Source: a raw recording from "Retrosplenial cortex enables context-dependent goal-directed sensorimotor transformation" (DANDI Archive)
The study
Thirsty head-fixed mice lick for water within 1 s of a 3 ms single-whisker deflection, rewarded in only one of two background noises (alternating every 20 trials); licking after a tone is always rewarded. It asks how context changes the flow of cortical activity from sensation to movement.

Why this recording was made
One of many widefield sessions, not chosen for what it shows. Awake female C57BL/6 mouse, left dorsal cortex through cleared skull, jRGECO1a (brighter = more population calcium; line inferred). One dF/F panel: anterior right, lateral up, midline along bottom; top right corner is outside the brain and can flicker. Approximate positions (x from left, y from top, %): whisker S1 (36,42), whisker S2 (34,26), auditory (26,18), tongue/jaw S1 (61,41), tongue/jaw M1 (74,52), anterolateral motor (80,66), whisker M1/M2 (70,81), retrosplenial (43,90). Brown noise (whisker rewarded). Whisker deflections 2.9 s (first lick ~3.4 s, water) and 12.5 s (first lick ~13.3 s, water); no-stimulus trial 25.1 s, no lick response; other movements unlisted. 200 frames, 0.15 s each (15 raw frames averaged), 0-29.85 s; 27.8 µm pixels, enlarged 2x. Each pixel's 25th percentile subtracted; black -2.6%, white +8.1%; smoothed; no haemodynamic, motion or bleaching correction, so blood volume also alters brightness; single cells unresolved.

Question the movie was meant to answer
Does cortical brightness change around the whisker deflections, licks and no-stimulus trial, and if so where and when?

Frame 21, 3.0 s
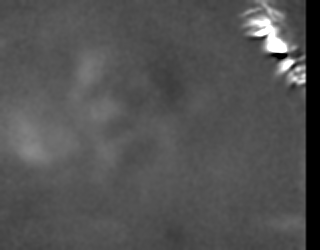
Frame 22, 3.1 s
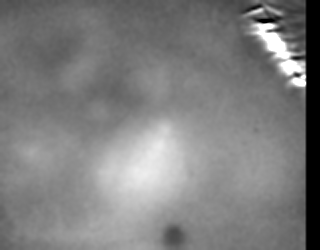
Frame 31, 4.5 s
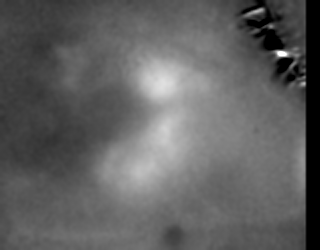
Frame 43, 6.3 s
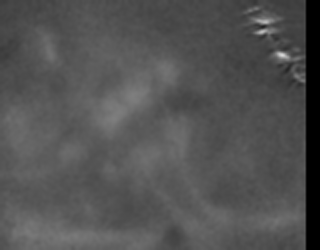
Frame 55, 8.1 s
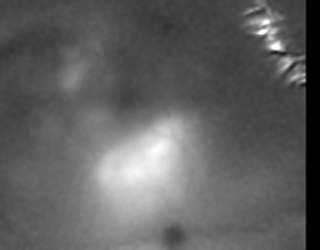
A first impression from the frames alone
Deep, sharply bounded, paired drops in posterior cortex. The notes place drops at 2.0 and 2.3, 22.35 and 22.65, and 24.3, 24.6 and 24.9 s. At 24.6 s the dark patch has a crisp, angular outline wholly inside cortex, and the reflections look steady, so motion or shadow is unlikely. The edges suggest an area-limited synchronised pause in firing, which is inference. A 0.3 s spacing equals two frames, the sampling limit, so the true rhythm could be faster and aliased.

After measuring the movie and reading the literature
Brief repeated dimming in mouse visual cortex
In three short bouts in one 30-second clip, the back of a mouse's cortex dimmed and recovered within a fraction of a second; this probably is a known slow 'idling' rhythm of visual cortex, but the movie is sampled too coarsely to prove a rhythm.

What could not be shown comes first. No 100 Hz frames, spiking, eye video or visual landmark were available, so the rhythm, its frequency, reduced firing and the identity of the areas are untested. The 'sharp' boundary is not supported: the patch at 24.6 s has an edge about 0.42 mm wide, like bright patches in the same movie. Pairing fits 2 of 3 bouts and in this movie depends on the threshold used.

What is seen is real. In 3 of 3 bouts posterior cortex falls to the display floor and recovers within one to a few frames; in two it does so twice on alternate frames and rebounds by 4-5% in 0.15 s. The medial, retrosplenial band falls with it while anterior cortex stays near baseline. Reflections are steady at six of seven frames checked.

Repeated close troughs occur in 3 of 5 calcium movies, from 2 of 4 mice; the other two mice have one trough each. The single tdTomato mouse has none at the same threshold, but one if the threshold is scaled to its noise. The footprint recurs over eight bouts (map correlation 0.76-0.95), though bouts were chosen on the posterior region.

Could the processing have made this? Averaging 15 frames, subtracting a fixed percentile per pixel and excerpting cannot create a local drop that reverses between frames. Averaging does distort rhythm: simulated 4 Hz appears at 2.67 Hz and 5 Hz at 1.67 Hz with 0.30 of its size. So the 0.3 s spacing is set by sampling, and clipping exaggerates the outline.

The most likely cause is the known 3-6 Hz rhythm of visual cortex. The nearest paper opened, PMC12894671, reports spontaneous 5-Hz bouts of about half a second shared by V1 and retrosplenial cortex; PMC7758730 measured 3-6 Hz calcium fluctuations in pre-stimulus quiescence. Against this: spacing here suits 3-4 Hz better than 5 Hz; in this mouse's other session somatosensory regions have more troughs than posterior cortex (17 against 9); movement is not lower at troughs elsewhere; burstiness is also present in the control. I put this at about 0.6, with irregular local pauses the main rival at 0.28. The published decay of jRGECO1a in Thy1 lines (110-180 ms) makes such fast falls possible, but the line is inferred.

The source paper, searched by keyword, does not describe these events. What remains as new is only their visibility as single events in this task. Raw 100 Hz frames would settle the frequency.

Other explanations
1) Irregular, locally synchronous pauses (OFF-period-like or drowsy): for, third bout is not paired, patches differ between frames, S1 takes part in the other session; against, close repeats in 3 of 5 calcium movies. Not separable here. About 0.28.
2) Post-excitation falls after visual or eye-movement input: no eye video, untestable. About 0.04.
3) Blood volume or movement: for, no correction and one noise-scaled trough in tdTomato; against, speed, locality, steady corner at six of seven checked frames. About 0.04.
4) Exposure, splice, averaging or display fault: see full report; local reversals cannot come from these. About 0.02.
5) Epileptiform events (PMC5604087, opened): large brief flashes, mostly anterolateral, typically absent in visual cortex; wrong sign and place. About 0.02.

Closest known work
Nearest: PMC12894671 (opened, passages). Voltage imaging in awake mice: spontaneous 5-Hz bouts, about 0.5 s, in V1 with co-occurring retrosplenial oscillation (retrosplenial spontaneous rate 0.085 Hz), not detected in barrel or motor cortex. Same: areas (inferred here), duration, approximate rate. Differs: voltage, frequency resolved, no task; and here S1 shows troughs in the other session.
PMC7758730 (opened, passages): widefield calcium, 3-6 Hz fluctuations in pre-stimulus quiescence, global, tied to disengagement, mostly local spiking. Differs: power, not single drops.
PMC5604087 (opened, passages): epileptiform flashes; sign and place differ.
PMC6181368 (opened, passages): jRGECO1a kinetics only.
PMC8018737 and PMC10790627 (abstracts only): 5-Hz and 4-8 Hz visual rhythms.
Left as new: only that such drops are visible as single events in jRGECO1a widefield during this whisker task.

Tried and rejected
Crisp area boundary: edge width is ordinary. Retrosplenial band leading (frames 13, 149, 161): cross-correlation peaks at lag 0. Low movement as a general condition: fast-signal SD is higher in low-motion frames here (0.88 vs 0.52) but lower in the other movies. Burstiness as evidence: present in the control too. Pairing as proof of rhythm in this movie: threshold-dependent. Pre-trial timing: 9 of 22 troughs fall in the 2 s before a trial (20-28% of the time), but they cluster in bouts and were not tested for significance. True frequency: not recoverable.

